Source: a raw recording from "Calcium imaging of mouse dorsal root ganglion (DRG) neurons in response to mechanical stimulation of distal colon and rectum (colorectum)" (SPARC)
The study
The authors image whole DRGs (T12 to S1) kept connected to the mouse colorectum ex vivo in warm Krebs solution, apply distension, mucosal shear and then chemicals to the gut, and ask which sensory neurons respond and where they lie.

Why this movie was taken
It is one of many recordings made to survey colorectal afferents ganglion by ganglion; it was not chosen for what it shows and may be uneventful. It shows the T12 ganglion of a male mouse (13.5 weeks, saline group). VGLUT2 sensory neurons express GCaMP6f (brighter when calcium rises); only a small share of a ganglion's neurons serve the colon. The stimulus, read from the file name, is fluid flow along the colorectal lining (20-30 ml/min in the record); onset times are not recorded. Top: widefield fluorescence, reduced in size. Bottom: the same field aligned, each spot's rise over baseline relative to its surroundings (black none, white 4%), lightly smoothed; it hides field-wide changes, and movement, focus shifts, debris or dust can light it up. 180 frames, 0 to 21.8 s, one kept in 10, so brief events can be missed. Scale not recorded.

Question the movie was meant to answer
Do any neurons in this ganglion change their calcium signal during mucosal shear of the colorectum, and if so, which and when?

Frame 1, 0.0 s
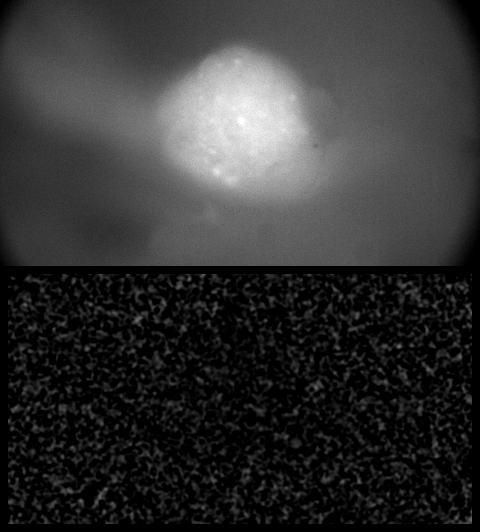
The T12 ganglion is at rest here, with no soma showing a calcium rise that stands out. It is a packed cluster of sensory neuron cell bodies, and the dim bands leaving it on two sides are probably the dorsal root and spinal nerve carrying their axons. Each neuron is pseudounipolar: one axon branch runs to the periphery, the other to the spinal cord. In mouse tracing work most distal colon afferents sit in L6, with fewer in T13 to L1 and only scattered cells at T10 to T12 [PMC11263295], so few responders are expected.

Flow along the mucosa should deform endings in the gut wall and open mechanosensitive channels. Spikes then travel to the ganglion and invade the soma, where voltage-gated calcium channels open and GCaMP6f brightens within a fraction of a second; in DRG somata it usually takes 1 to 2 s to return to baseline [PMC6513768]. The soma thus reports firing that began centimetres away.

The ganglion glows diffusely because VGLUT2 drives the sensor in many neurons, stacked in depth. A few brighter somata stand out near its centre and along one margin, but steady brightness may reflect more sensor, higher resting calcium or better focus, not firing. The change map shows mainly fine speckle, about a quarter weaker over the ganglion than outside it, as photon noise would be where tissue is brighter.

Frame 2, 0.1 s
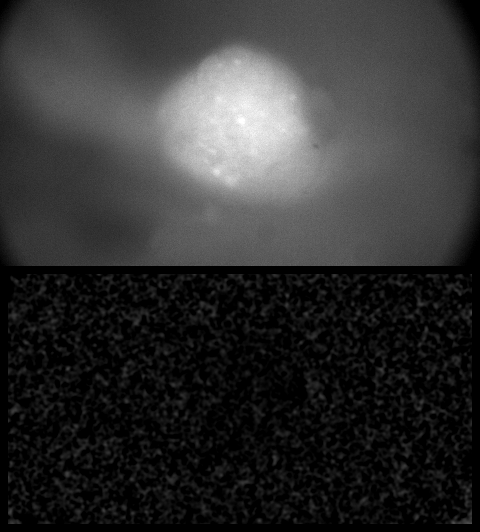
The T12 neurons stay at rest over this first tenth of a second, with no soma showing a calcium rise that stands out from its surroundings. The speckle in the change map is fainter than before and still has no cell-sized patch inside the ganglion, which fits noise better than firing. The bright somata near the centre and along the margin persist without a matching rise, so their brightness is for now better read as sensor level, resting calcium or depth than as new spiking. Small differences in how crisply some somata appear are probably slight focus or tissue movement.

The interval says little about mucosal shear. GCaMP6f could begin to report a burst within this time, but we do not know whether flow has started, and a lone spike in a deep or blurred soma could stay below the noise. For now this serves as a short baseline.

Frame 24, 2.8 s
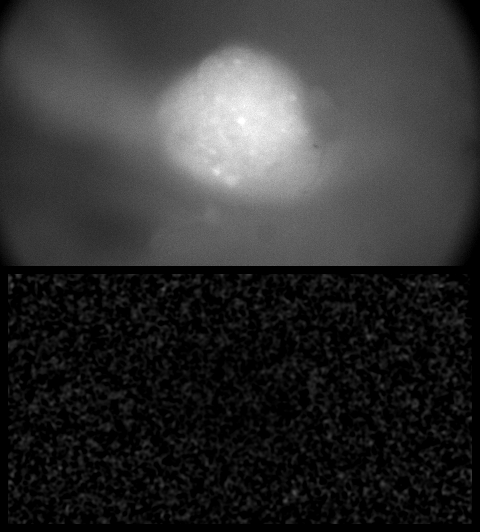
The T12 neurons stay quiet through these 2.7 s, and no soma develops a calcium rise that lasts from one moment to the next. Sustained firing should have shown: spikes a fraction of a second apart add calcium faster than the soma clears it, so GCaMP6f would climb and hold as a cell-sized patch. The bright somata at the centre and along the margin keep their places and their contrast, which further favours sensor level, resting calcium or depth as the reason they stand out.

The one thing above the speckle is a faint patch at 0.6 to 0.7 s just outside the margin opposite the broader root or nerve trunk, beside a darker strip. It lies beyond the cell bodies, so a slight shift of the ganglion's edge explains it better than calcium. Otherwise the tissue is steady: the upper soma on that margin holds nearly the same contrast from frame to frame.

Either flow has not begun, or it has not recruited a detectable T12 afferent. Single spikes, or responders deep in the ganglion, could still go unseen.

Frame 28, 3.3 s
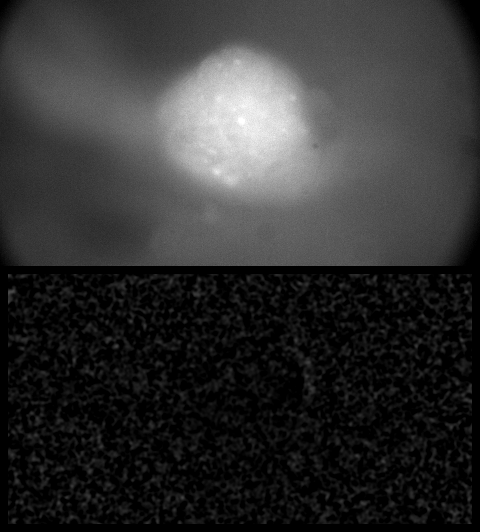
The T12 neurons still show no calcium rise over this half second, but one stretch of the ganglion's margin has probably shifted or changed focus. By 3.3 s a faint arc of apparent increase follows the margin opposite the broader root or nerve trunk, with a darker strip just inside it. A firing neuron should instead fill a rounded, soma-sized patch and hold it while calcium is cleared. A thin paired band tracing the edge is what bright tissue gives when it shifts or defocuses against a dimmer background. The disturbance is local: the rest of the ganglion stays in place to within a small fraction of a soma's width, and its other somata keep their contrast.

The ganglion is still tethered to the gut through its nerves, so flow or muscle contraction could tug on one side of it, as could bath currents; the movie cannot tell these apart, so the arc does not date the start of shear. The bright central and lower marginal somata remain steady, with no sign of a recruited afferent.

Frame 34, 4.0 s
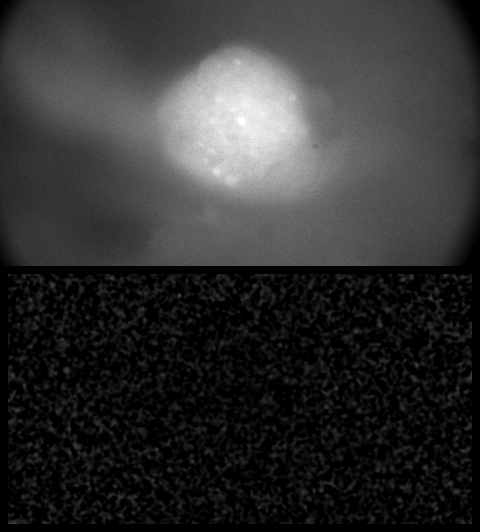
The neurons still show no calcium rise, but the margin opposite the broader trunk does not simply settle: its upper soma starts to blink. The arc persists at 3.4 s, weakens by 3.5 s and is no longer distinct by 4.0 s, without ever filling a soma. At 3.4 and 3.8 s the upper marginal soma loses about a fifth of its contrast and regains it by the next sampled frame, which it did not do in the first 3 s. Calcium cannot readily explain this. In DRG somata GCaMP6f usually needs 1 to 2 s to return to baseline [PMC6513768], and firing would brighten the cell rather than dim it for a tenth of a second.

Mechanical movement that tilts or shifts this edge is the likelier cause. It could come from gut contraction, flow or a pulse in the bath, and its start beside the arc suggests one disturbance reaching this side. If that was the start of flow, it was not followed within this interval by detectable firing in T12 neurons. The central and lower bright somata remain steady, so no mucosal shear responder has appeared by 4.0 s.

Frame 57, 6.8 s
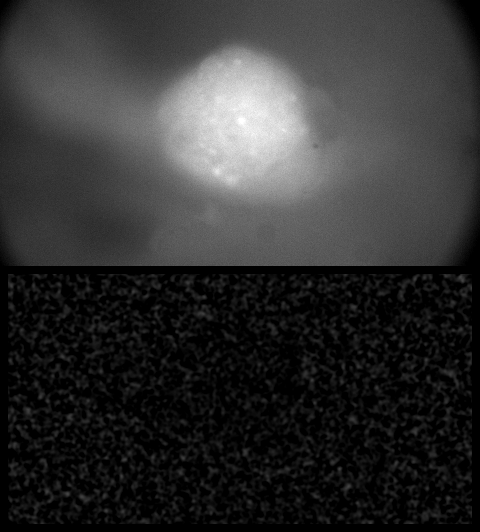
The T12 neurons remain quiet over these 2.8 s, and no soma builds a calcium rise that persists. The margin opposite the broader trunk keeps moving. A faint patch lies on its inner side at 4.9 s; from 5.6 to 5.8 s a dark patch there is paired with a strip of increase just outside, much like the arc at 3.3 s, and the pairing recurs from 6.1 to 6.5 s. The upper marginal soma continues to dim and recover roughly three times a second, the sharpest dips coming near 5.5 and 5.8 s; because frames are sparse, the true rate could be faster. The other somata do not blink, so this is a local mechanical disturbance, perhaps from a pump, flow or the nerve on that side.

If flow is already on, neuronal silence would not be surprising. In single-fibre recordings from mouse colon, mucosal afferents made up about 25% of mechanosensitive fibres in the pelvic nerve, which feeds lumbosacral ganglia, but only 4% in the splanchnic nerve that would supply T12 [PMC6288476]. Flow may equally not have started.

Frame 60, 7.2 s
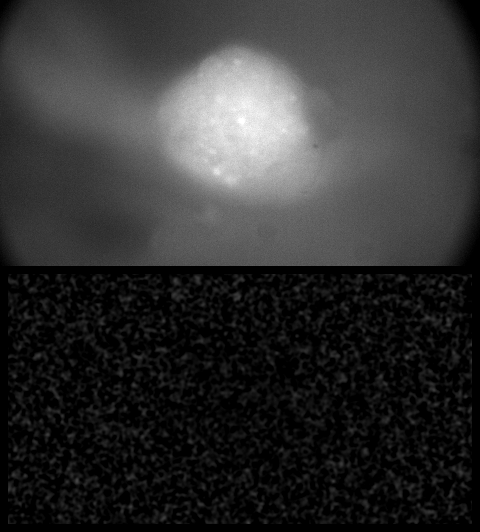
The T12 neurons stay quiet over this 0.4 s, with no soma showing a calcium rise that lasts. The nearest thing to a candidate is a small spot at the margin that showed the earlier arc: weak at 6.8 s, clear of the speckle at 6.9 and 7.1 s, and gone by 7.2 s. It lies on the outer side of the edge with no soma beneath it, and it is over in about 0.3 s, well short of the 1 to 2 s that GCaMP6f usually takes to return to baseline in DRG somata [PMC6513768]. A slight displacement of the edge therefore remains the likelier cause.

The upper marginal soma is in one of its soft phases at both ends of the interval, as part of the repeated blinking on this side, while the lower somata change no more than their usual frame-to-frame scatter. Nothing suggests new calcium entry. The bright central and lower marginal somata are unchanged, so there is still no mucosal shear responder, and no sign of when flow begins.

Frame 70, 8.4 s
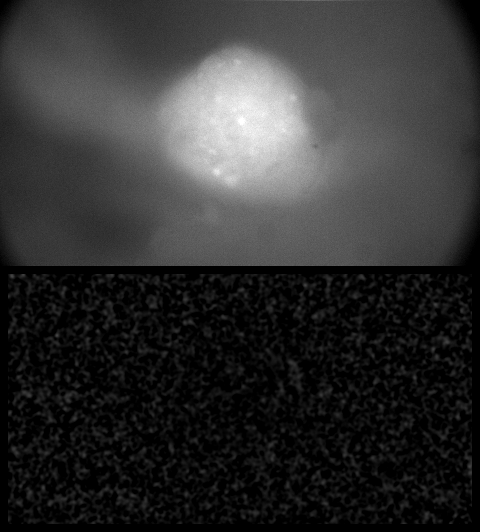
The T12 neurons stay quiet over this 1.2 s, and the signals that appear look like the margin moving rather than a neuron firing. At 7.9 s a brief patch lights the lower part of the stretch opposite the broader trunk and is gone by the next few frames. By 8.4 s a faint elongated band lies farther up the same margin, just below a bright soma there. Calcium entering through voltage-gated channels should fill a rounded cell body and stay within it; these signals run with the edge, change place in half a second and match no clear soma.

The upper marginal soma swings between soft and crisp several times over the interval and is at one of its crispest moments at 8.4 s. One bright lower soma is crisper then too, while the others stay within their usual scatter, so there is no general loss of focus. Local movement of this side of the ganglion fits best. A weak transient in a buried soma is not excluded, but a GCaMP6f response to sustained firing would persist and round up. For now, no mucosal shear responder is established.

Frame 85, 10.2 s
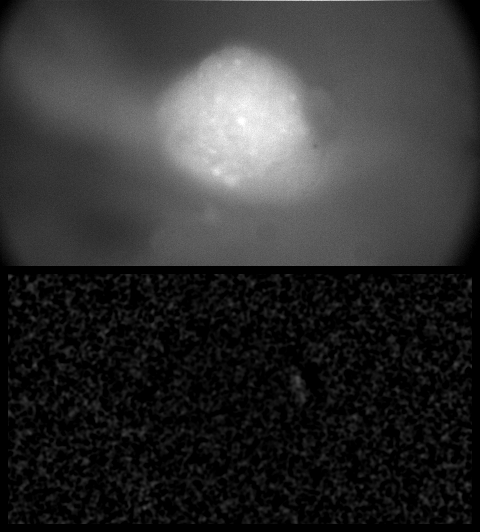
The T12 neurons stay quiet for most of these 1.8 s, and the one late signal again looks like the margin moving. The faint band opposite the broader trunk fades after 8.4 s and is lost in the speckle by 9.0 s, so it was not sustained firing. Diffuse traces return on the inner side of the edge near 9.5 and 9.9 s, and at 10.2 s a brighter, elongated patch stands on nearly the same stretch, just below the upper marginal soma.

A weak calcium rise in a buried neuron there remains possible, because the patch is more compact than before and follows fainter traces in the same place. However, a dark strip lies along its outer side, the reverse of the 3.3 s pairing, so the edge probably shifted the other way this time. The upper marginal soma keeps blinking through the interval, each dip lasting about a tenth of a second, which is too fast for calcium clearance and shows that this side of the tissue is moving. Other somata do not blink with it. No mucosal shear responder is established, but this spot is the one to follow.

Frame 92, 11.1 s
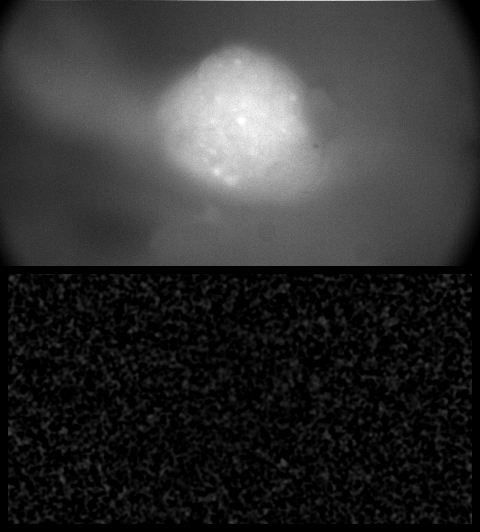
The candidate spot below the upper marginal soma turns on and off too abruptly for sustained firing, so movement remains the likelier cause. It persists at 10.4 s, vanishes by 10.5 s, returns at 10.7 and 10.8 s, then fades until it is lost by 11.1 s. A soma could fire two bursts this close together, but calcium must be pumped out or buffered and then released from GCaMP6f, so a fall into the noise within about 0.15 s would be unusually fast.

The dark outer flank accompanies the spot when it is clear, and the upper marginal soma is crisper at 11.1 s, with the spot gone, than at 10.2 s. Both fit an edge moving back and forth through focus, perhaps with pulses in flow or the bath. The spot sometimes looks compact and nearly soma-sized, so the earlier argument from its elongated shape is weaker; its timing now counts for more. No mucosal shear responder is established.

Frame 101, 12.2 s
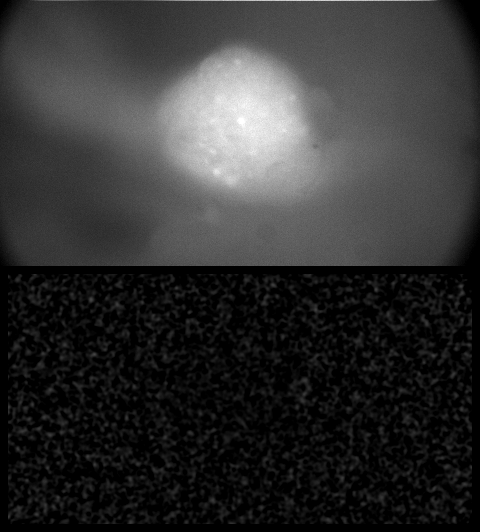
The T12 neurons stay quiet over this 1.1 s, and the candidate below the upper marginal soma weakens rather than building into a response. It flickers back at 11.2 and 11.3 s with a dark strip on its outer side, is lost by 11.4 s, and after that leaves only traces barely above the speckle. Those traces do not hold one place: near 11.7 s the faint signal sits higher, close to the marginal soma, and at 12.2 s slightly lower. Calcium entering a firing soma would stay within that cell, so if the traces are real at all, their wandering fits an edge sliding in and out of focus.

The upper marginal soma goes on dimming and recovering about three times a second, as it has since shortly after 3 s, and happens to be soft at 12.2 s. That steady repetition fits a mechanical drive on this side better than an occasional tilt of the whole ganglion. Another faint spot, near the lower margin, lasts only from 11.1 to 11.2 s, too brief to call firing. No mucosal shear responder has appeared.

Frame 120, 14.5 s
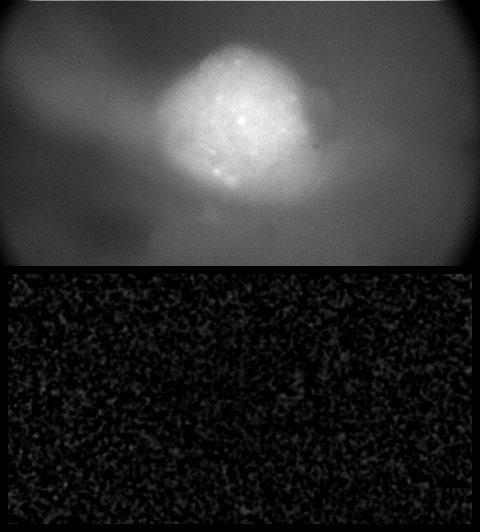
Two things happen at once in these 2.3 s: the margin moves again, and one small bright soma about three soma-widths inside it begins to brighten. The margin gives a clear patch on its outer side at 12.3 to 12.4 s, then one on its inner side from 13.5 to 14.1 s, spreading and changing shape before it breaks up. As before it has a darker outer flank and follows the edge, so movement remains the likelier cause.

The small soma behaves differently. Its contrast starts to climb near 13 s, the change map picks it up as a compact spot at 13.9 to 14.1 s, and it is lit again at 14.5 s. The spot stays in the same place on a cell that was already visible. A slow climb over about a second fits calcium adding up from repeated spikes: in DRG somata GCaMP6f transients start to sum above about 0.5 spikes per second [PMC6513768]. The rise is only about half a per cent of local brightness, however, and a small focus change at that cell could mimic it.

The bright central and lower marginal somata show no matching rise. This is the first candidate that is soma-shaped and stationary, but nothing yet ties it to mucosal shear, because the onset of flow is unknown.

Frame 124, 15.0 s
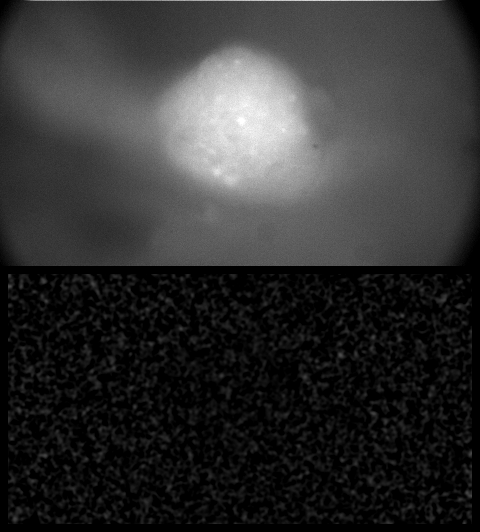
The margin signal dies away over this half second, while the small soma inside it stays raised. At 14.5 to 14.6 s two compact spots are lit, one on the small soma and one on the margin beside it. The margin spot fades over the next two frames. The soma dips to the speckle level in single frames but, averaged, stays above its level before 13 s. This separates the two signals: an edge sliding out of place would not leave one cell body brighter behind it.

For the soma, continued low-rate firing is a reasonable guess, since each new spike would top up GCaMP6f before it had cleared. A slight focus change at that depth is the main alternative. Against it, the neighbouring somata do not brighten with it, and the upper marginal and one lower soma look softer at 15.0 s. A speck near the margin at 15.0 s is no stronger than one outside the ganglion, so it is probably noise. If flow is on, this cell is the only one that might be answering it.

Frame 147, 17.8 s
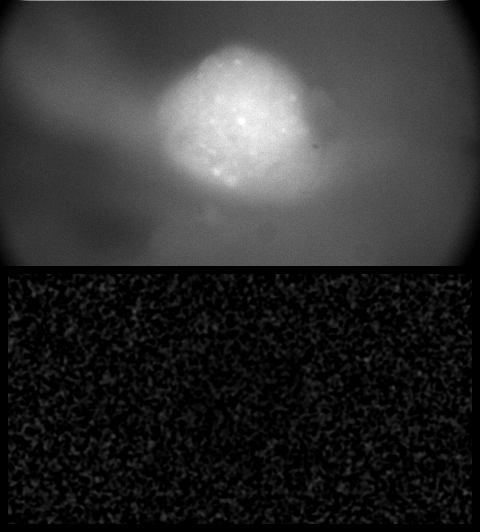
The small soma inside the margin holds its brightness for most of these 2.8 s, which makes it the one cell with a sustained rise. It stays above its earlier level, with repeated small peaks, reaches its highest near 17.2 s, and drops part of the way back by 17.5 to 17.8 s. Averaged from 13.8 to 17.4 s, it gains about 0.7% of local brightness; among some 90 other bright spots in the ganglion the next largest gain is 0.15%. A rise held for several seconds and then falling within about half a second fits a neuron firing repeatedly at a low rate and then slowing, since single GCaMP6f transients in DRG somata fade in 1 to 2 s [PMC6513768].

Focus is the main doubt, because the spot also becomes slightly narrower as it brightens. Yet its total light rises by about an eighth, and its neighbours do not sharpen with it, so refocusing alone is a poor fit. The change is still far below the 3% jump within 0.2 s that similar recordings have used to call a transient [PMC6513768].

The margin shows only brief flickers, and its upper soma keeps blinking. The small soma is a candidate; whether mucosal shear drives it cannot be said while flow onset is unknown.

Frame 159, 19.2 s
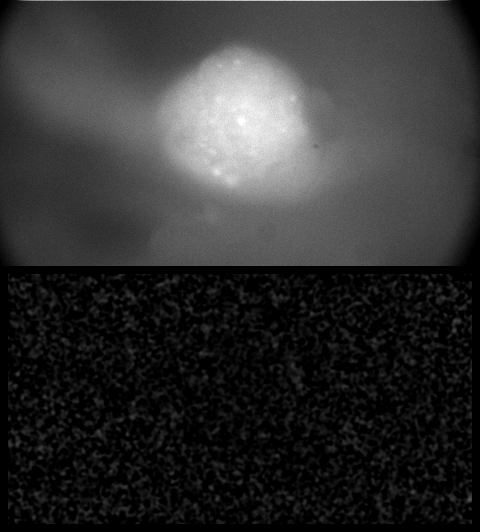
The small soma inside the margin is settling over these 1.4 s, with no new peak to match the one near 17.2 s. Its contrast slips from midway towards its level before 13 s, which fits firing that has slowed, with calcium being pumped out and GCaMP6f releasing what remains. A drift in focus at that cell would look similar, so the fall does not decide between them.

The margin continues to move. At 18.0 s a dark patch appears just inside it, with at most a faint increase on its outer side, and it is gone by 18.3 s. Weak, ragged increases follow at 19.0 s outside the edge and at 19.2 s on it. Spikes add calcium rather than remove it, so a buried neuron would not explain the dip; an edge sliding one way and then the other could produce both. The upper marginal soma keeps blinking and is crisp at 19.2 s, and the central somata are unchanged. No second cell joins the candidate, and no mucosal shear responder is established.

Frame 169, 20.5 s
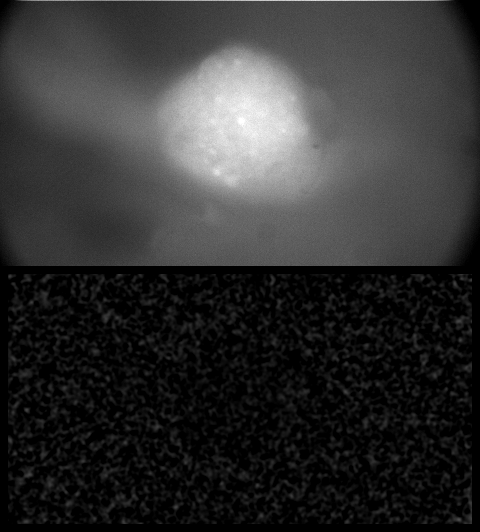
The small soma inside the margin makes a modest, brief return, while the margin flickers on both sides of its edge. The soma's contrast lifts slightly near 20 s, with its clearest moment at 20.3 s, and falls back by 20.5 s. It is weaker and shorter than its rise before 17.5 s and close to the noise, so another short run of spikes is possible but not shown.

At the margin the ragged increase of 19.2 s fades, then at 19.6 s faint patches lie both inside and just outside the edge. Calcium in one buried afferent could give the inner patch but not the one beyond the cell bodies, so movement explains the pair more simply. Neither lasts; a mechanosensitive afferent driven repeatedly by flow would have kept adding calcium and held GCaMP6f up.

The upper marginal soma is in a soft phase at 20.5 s, as it has been several times a second, while the central soma stays bright. A faint speck over the broader trunk lies away from the cell bodies and barely exceeds the speckle, so it is probably noise. Whether flow is on remains unknown.

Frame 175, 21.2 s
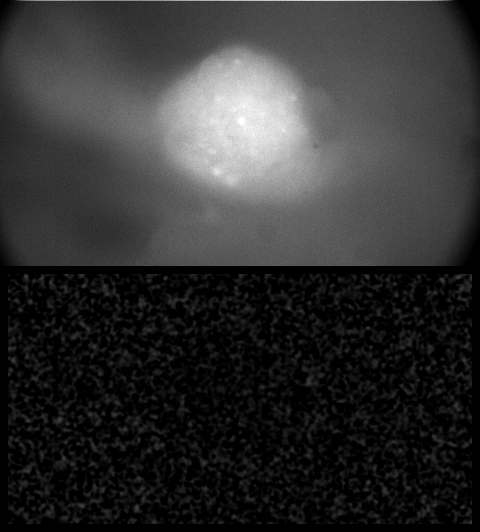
The T12 neurons stay quiet over these 0.7 s: the small soma inside the margin remains near the level it had before 13 s, and only the margin flickers. A dark patch appears there at 20.9 s. By 21.1 s a weak increase lies beside it, and at 21.2 s this is a ragged spot a little above the speckle, with the dark patch still next to it. Spikes in a buried neuron could add the faint increase, but they would not produce a dip that comes first and persists beside it. As at 18.0 to 19.2 s, an edge sliding slightly explains both more simply.

The upper marginal soma has swung from soft to crisp again by 21.2 s, in keeping with its blinking since about 3.4 s. The other somata change no more than their usual scatter, so there is no sign of a general tilt or of calcium shifting in many cells. The speck over the broader trunk did not persist, as expected of noise. No mucosal shear responder is established.

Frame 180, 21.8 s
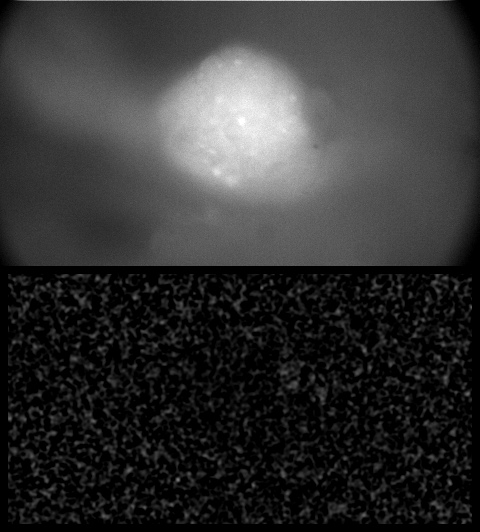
The T12 neurons end the recording with no cell still clearly raised. The spot beside the margin at 21.2 s is lost by 21.3 s. From 21.6 s a faint increase lies slightly farther inside the ganglion, near the upper marginal soma, and by 21.8 s a second lies just outside the edge. Calcium in a buried afferent could produce the inner patch, but not the one beyond the cell bodies, so a shift of the edge is likelier. Speckle also strengthens across the whole field at 21.8 s, as at 0.0 s, probably because smoothing has fewer frames at the ends, so these patches deserve less weight.

Over 21.8 s one small soma inside the margin stayed brighter for about 4 s, from near 13.5 to 17.4 s. It is the only candidate, weak and without a known flow onset to tie it to. Silence elsewhere would fit the rarity of mucosal afferents in the splanchnic supply, about 4% of its mechanosensitive colonic fibres [PMC6288476]. The margin's blinking since 3.4 s might come from flow reaching the tissue, but a pump or the bath could do the same, and brief or deep firing could be missed.

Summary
T12 sensory neurons can report events in the gut from a distance: mucosal flow should deform their endings, spikes should travel to the soma, and calcium entering there should brighten GCaMP6f. In this recording one small soma, about three soma-widths inside the margin opposite the broader trunk, showed the only sustained rise. It began to climb near 13 s, stayed raised from about 13.8 to 17.4 s, peaked near 17.2 s and then largely settled. The gain was about 0.7% of local brightness, while no other bright spot gained more than 0.15%. The somata at the centre and lower margin showed no matching rise, although the central one is close to the top of the display scale.

The margin itself gave a different signal. A thin arc appeared there at 3.3 s, and from 3.4 s to the end the upper marginal soma dimmed and recovered about three times a second, or faster if the sparse frames hide the true rate. Patches came and went along this stretch, clearest at 10.2 to 11.3 and 13.5 to 14.1 s, often with dark partners or beyond the cell bodies. GCaMP6f in DRG somata usually needs 1 to 2 s to recover [PMC6513768], so these flickers are too fast for calcium and point to local movement.

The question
One neuron may have changed its calcium signal: the small soma, from about 13.5 to 17.4 s. It is a candidate, not an established responder. Its rise is far below the 3% within 0.2 s used to call transients in similar work [PMC6513768], and a slight focus change there is not excluded, although its total light rose and its neighbours did not sharpen. In a recording of the same ganglion and plane during probable distension, this soma also rose slowly by about 0.5%, so the change is not specific to shear. A different soma in that recording rose 2.5% within about 0.6 s and faded in about 1.5 s; nothing that strong occurs here.

The movie cannot show that T12 neurons ignore mucosal shear. Flow onset is unknown, and deep or brief firing could be missed. Few responders would be expected: distal colon afferents are only scattered at T10 to T12 [PMC11263295], and mucosal afferents are about 4% of mechanosensitive fibres in the splanchnic supply [PMC6288476].

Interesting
1. The small soma rose slowly in two recordings with different stimuli. Low-rate ongoing firing is my guess, with low to moderate confidence; slow focus drift is the rival. Imaging at full frame rate and several depths, alongside a calcium-insensitive fluorophore and with timed flow on and off, would separate them. Blocking spikes with tetrodotoxin would help, although some colonic afferents have resistant sodium channels.

2. One stretch of margin began to blink at about 3.4 s and never stopped, while the rest of the ganglion stayed still. Three other recordings of this ganglion lack the rhythm, including one with flow, though two are at another focal plane. A mechanical drive is likely, but whether it is flow, a pump or the gut pulling on the nerve is open. Recording pump state and colorectal pressure, then repeating with flow stopped or nifedipine to relax the muscle, would test this; if it is flow, it would date the stimulus.

3. A few somata stayed bright throughout without transients. They could express more sensor, hold higher resting calcium, be injured, or simply lie in focus; I cannot choose among these. Fluorescence-lifetime or ratiometric calcium measurement, a viability dye, and tracing from the colon would show their state and whether any supply the gut.

